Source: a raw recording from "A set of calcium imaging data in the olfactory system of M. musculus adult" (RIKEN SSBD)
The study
The collection is in vivo two-photon GCaMP imaging of sensory neurons, their axon terminals in olfactory bulb glomeruli, and mitral/tufted cells. It was made to compare activity during nasal airflow with activity during odors at several dilutions.

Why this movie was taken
It is one trial of a concentration series that also has blank trials, in a living, tracheotomized adult mouse (file label Mouse2) under artificial sniffing, one cycle per 0.6 s (inferred). GCaMP3 (brighter when calcium rises) reports mitral/tufted cells, inferred to be dendrites in glomeruli. The odor, a mixture containing valeraldehyde at 1:900, is read from a file label; proportions are unknown. Stimulus times were not recorded; odor onset near 55 s is inferred from other trials of the series, and offset is unknown. Both panels show the same 509 x 24 µm strip. Top: fluorescence, lightly smoothed. Bottom: dF/F against the 48-53 s mean, blurred 4 µm: black no change, red +30%, yellow +80%, white +150% or more, blue -25%, cyan -50%. The 207 frames, 0.106 s apart (each the mean of 3 scans), cover 48.0-69.8 s of a 73 s recording. There is no motion or bleaching correction, and detector offset is not subtracted.

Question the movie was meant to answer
Does calcium in this strip change around the inferred odor time or with the sniff cycle, and if so where, when and in which direction?

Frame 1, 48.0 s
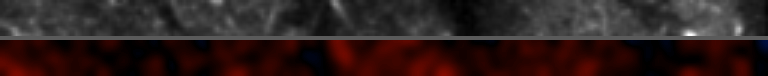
The strip crosses the dendrites of mitral and tufted cells, the output neurons of the olfactory bulb, most likely where their tufts fill the glomeruli. Each glomerulus collects axons from sensory neurons sharing one odorant receptor. Those axons release glutamate onto the tufts, while periglomerular and short-axon cells shape the excitation through inhibition, so a tuft's calcium can rise or fall with odor. Airflow alone can also drive the circuit: in other work, sensory neurons respond to mechanical pressure and mitral/tufted activity locks to the sniff. Here the animal breathes through a tracheal tube, so nasal airflow is set separately, about one cycle per 0.6 s. The trial tests whether the odor adds to, replaces or suppresses that rhythm.

About 7 s before the inferred odor onset, the cells are in their airflow-only state. GCaMP3 shows patches of diffuse neuropil, probably tufts of separate glomeruli, with darker gaps between them and a few thin bright processes. Calcium reads slightly above the 48-53 s mean along most of the strip, mostly well below +30% and a little stronger near the middle and at one end. This could be the high phase of a shared sniff rhythm, but slow drift, bleaching or noise would look the same in one frame.

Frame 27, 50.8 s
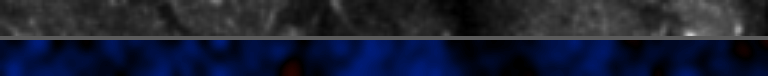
Still on airflow alone, the mitral/tufted tufts show no lasting change, but their calcium rises and falls with a regular beat shared along the strip. GCaMP3 peaks near 48.6, 49.2, 49.8 and 50.4 s and dips near 48.3, 48.9, 49.5, 50.1 and 50.8 s, so each cycle lasts about 0.6 s. The swings average about ±5% in the near-end tufts and ±5-10% in the rounded glomerulus and central tufts. Such quick, repeated returns rule out drift or bleaching as their cause.

The spacing matches the inferred sniff cycle, as expected if each airflow pulse excites sensory neurons and their glutamate briefly depolarizes the tufts; in other work, sensory axons and mitral/tufted cells lock to the sniff without odor (PMC7378796). The broad glomerulus beyond the large dark gap tends to peak slightly after the near-end tufts, by up to 0.1 s, hinting that glomeruli differ in sniff phase. Sideways tissue movement is negligible, though a small focus shift with each pulse could add to the swing.

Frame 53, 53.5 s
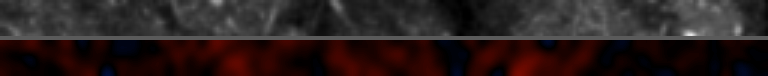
The mitral/tufted tufts are still on airflow alone, and their calcium keeps beating around the same mean with no lasting shift. GCaMP3 peaks near 51.0, 51.6, 52.2, 52.8 and 53.4 s and dips between, again one cycle per 0.6 s. A blank trial of the same series shows the same baseline beat at similar amplitude, so it belongs to the airflow state, with airflow probably driving sensory input and inhibition shaping it.

The swing is largest in the rounded, probably single glomerulus beside a dark gap, which reaches about +10% at 51.6 and 52.2 s, and in the central tufts. It is smaller in the glomerulus with the brightest processes, suggesting weaker airflow drive, and in the darker gaps, where uncorrected detector offset would also mute dF/F. The broad glomerulus again peaks slightly late, by roughly 0.05-0.1 s, which supports a real difference in sniff phase. A focus shift common to the strip would move all glomeruli at once and cannot explain that lag.

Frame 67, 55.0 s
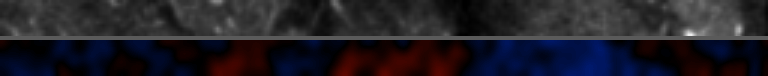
The mitral/tufted tufts keep their airflow beat up to the inferred odor onset, and then glomeruli begin to part. GCaMP3 peaks near 53.4-53.5, 54.0 and 54.6 s and dips near 53.7, 54.3 and 54.9 s along the strip, still about 0.6 s apart, with the broad glomerulus slightly late as before.

At 55.0 s the central tufts stand near +5%, although their airflow beat should place them near -5%, and the rounded glomerulus is also somewhat above its expected level. The near-end tufts are where the beat predicts, and the broad glomerulus is about -7%, near the bottom of its airflow range. The early rise in two glomeruli may therefore be the first sensory glutamate released by odor rather than another airflow pulse, though one frame cannot prove it. The low value in the broad glomerulus fits its later sniff phase, or the start of inhibition from periglomerular or short-axon cells.

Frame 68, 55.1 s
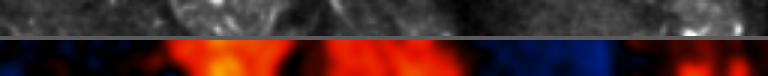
The mitral/tufted tufts of selected glomeruli now respond strongly, probably to the first sniff carrying odor. Within about 0.1 s, GCaMP3 in the rounded glomerulus climbs from near its mean to roughly +35-60%, and the central tufts reach about +30-40%. Both far exceed the airflow swings of about ±10%, and neither glomerulus rises at this moment in a blank trial of the series. Parts of the glomerulus with bright processes rise to about +30%. So steep a rise suggests near-synchronous firing: odor-activated sensory axons probably release glutamate together, and tufted and periglomerular circuitry may amplify it.

The response follows glomerular borders: the dark gap and the tufts at the near end stay close to baseline, as expected if only some receptors bind the mixture. Processes brighten in place, so a focus shift is unlikely to explain this. The broad glomerulus remains slightly low, barely below its earlier range, so inhibition there is still unproven. The slight elevation at 55.0 s was probably this response beginning.

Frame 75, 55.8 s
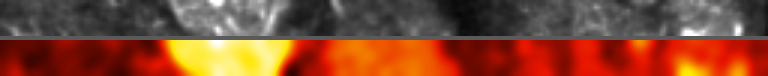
The mitral/tufted response builds in steps and recruits glomeruli at different latencies. In the rounded glomerulus, GCaMP3 climbs to about +80% by 55.3 s, levels off, then steps above +100% from 55.6 s. The central tufts reach about +45%, sag at 55.4 s and rebound to about +55% before easing slightly. The second rise peaks about 0.4-0.5 s after the first, so a second odor-laden sniff is probably adding glutamate release before GCaMP3 has decayed.

Meanwhile the near-end tufts and the broad glomerulus skip the airflow pulse due near 55.2 s: they stay about 4% and 9% below where their beat predicts. The near-end tufts do not skip it in a blank trial, so early inhibition spreading from the excited glomeruli is plausible. The broad glomerulus then nears baseline at 55.6 s and reaches about +20-30% in patches by 55.8 s; its receptor may bind the mixture more weakly. The near-end tufts rise to about +14%, more than twice their airflow peaks, but the blank shows an even larger rise there, so a flow change or residual odor at valve switching could drive it.

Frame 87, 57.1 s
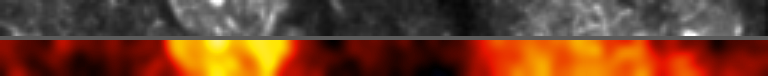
The odor response is moving between glomeruli: central tufts lose their calcium while the broad glomerulus gains it. GCaMP3 in the central tufts falls from about +50% at 55.8 s to below +20% at 56.7 s and nearly baseline by 57.1 s, with a small rebound each sniff. The rounded glomerulus holds about +65-95%, so odor is still driving the bulb. In a blank trial of the series, the central tufts rise more slowly and still average about +20% at this time. The odor therefore seems to take excitation away here, by fading receptor input or by inhibition of the tufts or sensory terminals.

The broad glomerulus rises in pulses, slipping to about +10-15% by 56.2 s, jumping to about +40% at 56.5 s, dipping, then reaching about +50% at 57.1 s. Peaks near 55.8, 56.5 and 57.1 s fit the sniff cycle, growing perhaps as odor or excitation builds. The rounded glomerulus now peaks 0.15-0.2 s ahead of it, so odor has widened their phase difference. Patches beside the bright processes fade, and near-end tufts pulse to about +10-15%, above their airflow range.

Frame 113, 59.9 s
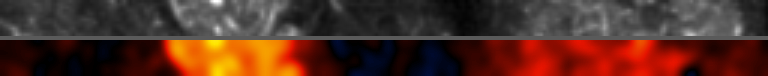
The odor response settles into sniff-by-sniff pulses that slowly shrink, while the central tufts slide from excitation to slight suppression. GCaMP3 in the rounded glomerulus peaks every 0.6 s, from about +80% at 57.5 s to +55% at 59.9 s, falling by some 25-30% between peaks. Each sniff probably renews sensory glutamate release, with the decline reflecting adaptation or inhibition. The broad glomerulus pulses from about +55% down to about +35%, some 0.15-0.2 s later in each cycle.

The central tufts pulse around a mean that falls from about +5% at 58 s to -3% by 59 s, dipping to about -9% near 59.6 s. In a blank trial they stay near +15% at that time, which strengthens the case for odor suppression. Inhibition could act on the tufts or on their input; in other mouse glomeruli, suppressed mitral/tufted calcium usually comes with less glutamate (PMC8059884). A rounded structure about 10 µm across at the rounded glomerulus's border has climbed steadily to about +50%. It is probably a cell body, perhaps of an external tufted cell, which are about that size (PMC7782477), accumulating calcium over many sniffs.

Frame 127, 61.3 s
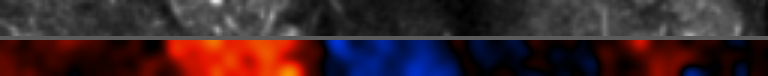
The broad glomerulus loses its response while the rounded one keeps firing and the central tufts sink further into suppression. In the broad glomerulus, GCaMP3 pulses to about +35% at 60.1 s and just over +30% at 60.6 s, but the next pulse fails: it falls to about +7% by 61.1 s and baseline by 61.3 s, leaving a few raised patches on its far side. Sensory drive has probably weakened through adaptation or falling odor, which a less sensitive receptor would lose first, though inhibition could also cut it.

The rounded glomerulus still pulses with each sniff, between troughs of about +25% and peaks of about +50-55% at 60.5 and 61.1 s, so its input persists. The border cell stays near +50-60% with little pulsing, as expected if its calcium clears slowly. The central tufts average about 5% below their mean and dip to about -10% at 61.3 s, while near-end tufts stay slightly raised and the same central tufts in a blank trial are still above baseline. That favors local suppression over bleaching, whether by inhibition or less sensory glutamate.

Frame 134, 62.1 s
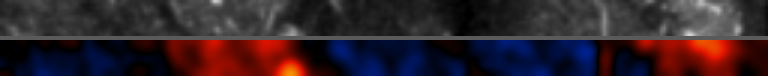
The glomerulus with the brightest processes begins a late, local excitation while the odor responses around it collapse. Its tufts are near baseline at 61.3-61.4 s, start rising at 61.5 s and average about +20% by 62.1 s, with about +35-50% in one part. The rise continues while the rounded glomerulus and near-end tufts peak at 61.8 s and fall again, so a shared sniff swing or focus shift explains it poorly.

The odor has probably just ended. In trials of the series at other dilutions, the main responses drop at about 61.3-61.6 s, and the rise in a blank trial ends then too; here the rounded glomerulus falls to about +20%, pulses to only about +33% and reaches about +16% by 62.1 s. Waning inhibition could then let the newly active tufts rebound, although a late receptor input cannot be excluded. The broad glomerulus sits about 7% below its mean and the central tufts about 5%, suggesting mild suppression or reduced airflow drive. The border cell eases to about +40-50%.

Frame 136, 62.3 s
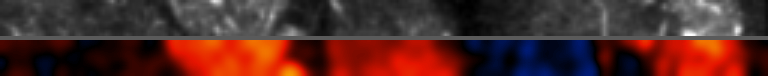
The central tufts abruptly leave their suppressed state and fire again, in step with a fresh surge in the rounded glomerulus. GCaMP3 in the central tufts goes from about -6% at 62.1 s to +9% at 62.2 s and +20-25% at 62.3 s, while the rounded glomerulus climbs from about +16% to nearly +40%. This joint rise comes about 0.6 s after the 61.8 s peak, so it fits one sniff driving both glomeruli. Since the central tufts stayed low through several earlier sniffs, this one probably met weaker inhibition or brought stronger input. The likely end of odor shortly before makes release from inhibition attractive, but it is unproven.

The rise does not appear in a blank trial, but a trial at 1:2700 shows it at nearly the same moment, so it depends on the preceding odor. The broad glomerulus stays about 5-7% low, which argues against a strip-wide focus shift. The border cell holds near its level as the rounded glomerulus rises. The glomerulus with the brightest processes widens its late excitation to about +30-45%, while near-end tufts return to about baseline.

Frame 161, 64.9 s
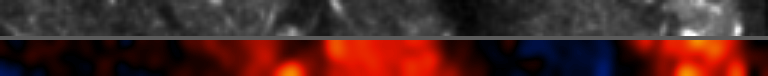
The central tufts turn their brief recovery into sustained, sniff-paced excitation, overtaking the rounded glomerulus, which is losing its response. GCaMP3 in the central tufts peaks every 0.6 s at about +38% (62.9 s), +40%, +45% and +46% (64.7 s), with troughs rising from about +6% to +22%. Peaks in the rounded glomerulus shrink from about +39% to +23%, and it stands near +12% at 64.9 s. This reversal resembles lingering odor drive fading while the central tufts are released from inhibition. A trial at 1:2700 shows the central rebound too, while at 1:100 these tufts stay strongly suppressed, so the balance depends on concentration.

The two glomeruli now peak together with the near-end tufts, rather than 0.15-0.2 s ahead as during odor, suggesting that airflow paces them again. The glomerulus with the brightest processes peaks about 0.1 s before them and averages about +40%, with parts near +60-70%. The broad glomerulus stays about 5% low and lags slightly; it is almost as low in a blank trial, so suppression by odor is unproven. The border cell remains near +45-55%.

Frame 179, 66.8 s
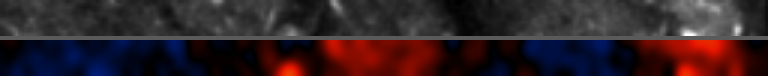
The mitral/tufted tufts keep beating with each sniff, now riding on selective late excitation that slowly wanes. GCaMP3 is high near 65.3, 65.9 and 66.5 s and low near 65.0, 65.7, 66.2 and 66.8 s, together in the rounded glomerulus, central tufts and near-end tufts. This spacing of 0.6 s equals the airflow beat before odor, so airflow probably paces sensory input.

The central tufts swing most, between about +15-20% and +40%, roughly twice their amplitude before odor, which suggests that they remain unusually excitable or still receive some odor drive. The rounded glomerulus alternates between about +17% and near baseline, only slightly above its airflow range. The broad glomerulus averages about 4% low but follows the beat at close to its earlier amplitude, peaking about 0.1 s late. The glomerulus with the brightest processes fades from about +35-40% to +20-30% and peaks about 0.1 s early. A focus shift common to the whole strip would not give these different phases, though it could add to the swing. The border cell eases to about +40-45%.

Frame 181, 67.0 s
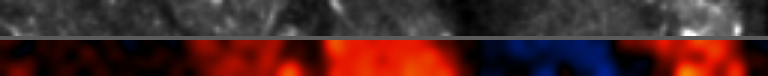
The mitral/tufted tufts enter the rising half of another sniff cycle, and the central tufts respond most strongly. Within 0.2 s, GCaMP3 in the central tufts climbs from about +15% to +33%, up to their border with the dark gap. The rounded glomerulus rises from near baseline to about +15%, and the near-end tufts from about -4% to +3%. All three reach their highs about one cycle after 66.5 s, so one airflow pulse probably renews receptor input to them all, with the central tufts still unusually excitable or receiving residual odor drive.

The broad glomerulus remains about 5% low and has not yet risen, as its later sniff phase predicts. The glomerulus with the brightest processes is ahead: it already reaches about +30% at 66.9 s. This spread of phases opposes a uniform brightness change, though local focus shifts may contribute. The border cell stays near +40%.

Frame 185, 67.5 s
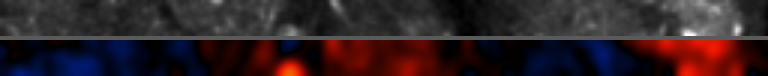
The mitral/tufted tufts complete this sniff cycle and fall together, with the late excitation of the central tufts waning slightly. GCaMP3 there peaks near +38% at 67.2 s, about one cycle after the last high, then drops to about +11% by 67.5 s, a little below the previous trough. The rounded glomerulus peaks with them near +19% and falls to about +3%, and near-end tufts sink to about -4%. Sensory glutamate release probably lapses between airflow pulses while feedback inhibition curtails firing. So deep a fall within 0.3 s may be fast for GCaMP3, so pulsing focus may still add to it.

The broad glomerulus rises from about -6% to near baseline at 67.3-67.4 s, as the others fall, then dips again. It therefore follows the rhythm about 0.1 s late, as in earlier cycles and before odor. The border cell changes little, and the glomerulus with the brightest processes, already past its own trough, averages near +22%.

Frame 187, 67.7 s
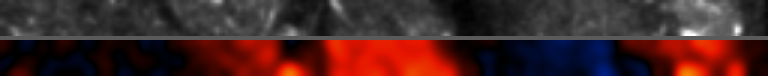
The mitral/tufted tufts start another sniff cycle, again largest in the central tufts. GCaMP3 there climbs from about +11% at 67.5 s to +21% at 67.6 s and +30% at 67.7 s, while the rounded glomerulus rises from about +3% to +12%. The central tufts have nearly reached this cycle's high, about a fifth below the +38% of 67.2 s, so their late excitation is indeed waning. The next airflow pulse probably releases sensory glutamate onto tufts that remain unusually responsive, but less so than a second before.

Near-end tufts rise in the same frames, from about -4% to +1%, with no clear lag. The broad glomerulus stays about 5% low while the others rise, consistent with its later sniff phase and against a uniform focus change. The glomerulus with the brightest processes peaks early, at 67.6 s, near +28%, with parts near +40%. The border cell stays near +35-45%.

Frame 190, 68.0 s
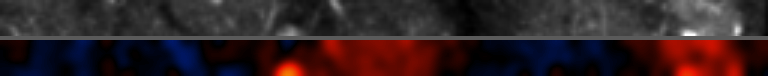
The mitral/tufted tufts pass the peak of this sniff cycle and lose calcium together, probably as sensory glutamate release lapses between airflow pulses and feedback inhibition takes hold. GCaMP3 in the central tufts is still near +29% at 67.8 s, then falls to about +14% by 68.0 s, approaching the last trough. The rounded glomerulus returns from about +13% to baseline. The peak came roughly 0.6 s after the previous one, one sniff cycle.

Near-end tufts peak at 67.7-67.8 s with the central tufts and drop to about -2%. The broad glomerulus moves toward baseline at 67.8-67.9 s, as the others fall, which again places it about 0.1 s later. The glomerulus with the brightest processes has already fallen to about +17% by 67.9 s and begins to recover at 68.0 s, ahead of the rest. The border cell holds near +40-50% with little pulsing, so its calcium clears slowly or it has separate drive.

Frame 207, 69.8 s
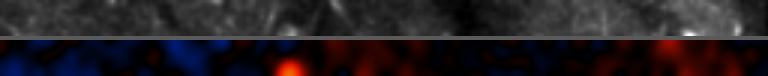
The mitral/tufted tufts keep their sniff rhythm while the late excitation beneath it drains away. GCaMP3 in the central tufts is high at 68.3, 68.9 and 69.5 s, one cycle apart, but these highs shrink from about +27% to +20%, and by 69.8 s the tufts are near +4%. Airflow probably still paces glutamate release while residual odor drive or rebound excitability fades. The rounded glomerulus and near-end tufts swing with them by less than about ±10%, back in their airflow range.

The broad glomerulus returns to its mean, pulsing between about -3% and +7% from 68.4 s, about 0.1 s behind the others. Any mild inhibition there has relaxed or airflow drive has returned; bleaching could not raise it. The glomerulus with the brightest processes fades to about +6% by 69.8 s, still slightly ahead in phase. The border cell remains near +45-50%, so its calcium outlasts the rest, probably through slow clearance or separate drive. A trial at 1:2700 shows the same border cell raised long after its neighbors, while in a blank trial it has returned to baseline.

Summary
Sensory axons sharing one odorant receptor release glutamate onto mitral/tufted dendrites within a glomerulus, where local interneurons shape the output. From 48 to 55 s, on airflow alone, GCaMP3 in the tufts beat at 0.60 s within about ±10%, the broad glomerulus lagging by about 0.1 s. At 55.0-55.1 s the rounded glomerulus and central tufts jumped above that range, while the near-end tufts and broad glomerulus skipped an airflow pulse. The rounded one passed +100% by 55.7 s and pulsed with each sniff as it declined. The central tufts peaked near +55%, returned to baseline by 57.1 s, averaged about 5% low from 59 to 62 s, then fired again from 62.2 s. The broad glomerulus joined about half a second late, reached +50% at 57.1 s and ended by 61.3 s. Odor probably ended near 61.5 s, when the glomerulus with the brightest processes began a second excitation. By 69.8 s most tufts were near baseline. Adaptation, inhibition and rebound probably shaped these courses, but none was measured.

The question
Largely yes. At 55.0-55.1 s calcium rises steeply in the rounded glomerulus and central tufts, then in the broad glomerulus by 55.8 s. A blank trial lacks the rounded and broad responses. However, its near-end and central tufts rise from about 55.3 s, to about +28% and +31%, so the near-end rise here (about +14%) is not odor-specific and part of the central one may not be. Decreases are weaker: the central tufts before 62 s, near +10% in the blank at 60 s, and the broad glomerulus at about 62-68 s, which the blank nearly matches. Sniff coupling is clear as a 0.60 s rhythm throughout, although airflow was not recorded. During odor the rounded glomerulus and central tufts peak 0.15-0.2 s ahead of the near-end tufts, and after about 62 s they are in step again, so odor shifts phase as well as amplitude. One trial per condition, without stimulus times, cannot separate odor offset from late input.

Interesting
1. The central tufts go from excitation to suppression to renewed excitation (55.1, about 59-62, 62.2 s onward). The rebound recurs at 1:2700 and is absent in the blank; at 1:100 these tufts stay suppressed. This could be lateral inhibition followed by release, or changing glutamate input, which accompanied nearly all mitral/tufted suppression in other work (PMC8059884). The sequence is fairly sure, its cause not. Vary odor duration with recorded valve times, image glutamate in the same glomeruli, and block GABA receptors locally.

2. A rounded structure about 10 µm across at the rounded glomerulus's border climbs slowly through the odor and stays near +45-50% at 69.8 s. Similar slow climbs occur in the other three odor trials and only weakly and late in the blank, so simple focus drift is unlikely. It is probably a cell body, perhaps an external tufted cell, but the strip cuts it off. Use volumetric imaging with a calcium-independent red label and trace the cell.

3. As two glomeruli begin to fire, the near-end tufts and broad glomerulus skip the airflow pulse due at 55.2 s. This could be fast interglomerular inhibition. The near-end dip recurs in the other three odor trials and not in the blank; the cause is a guess. Repeat with recorded airflow and many trials, and silence short-axon cells.

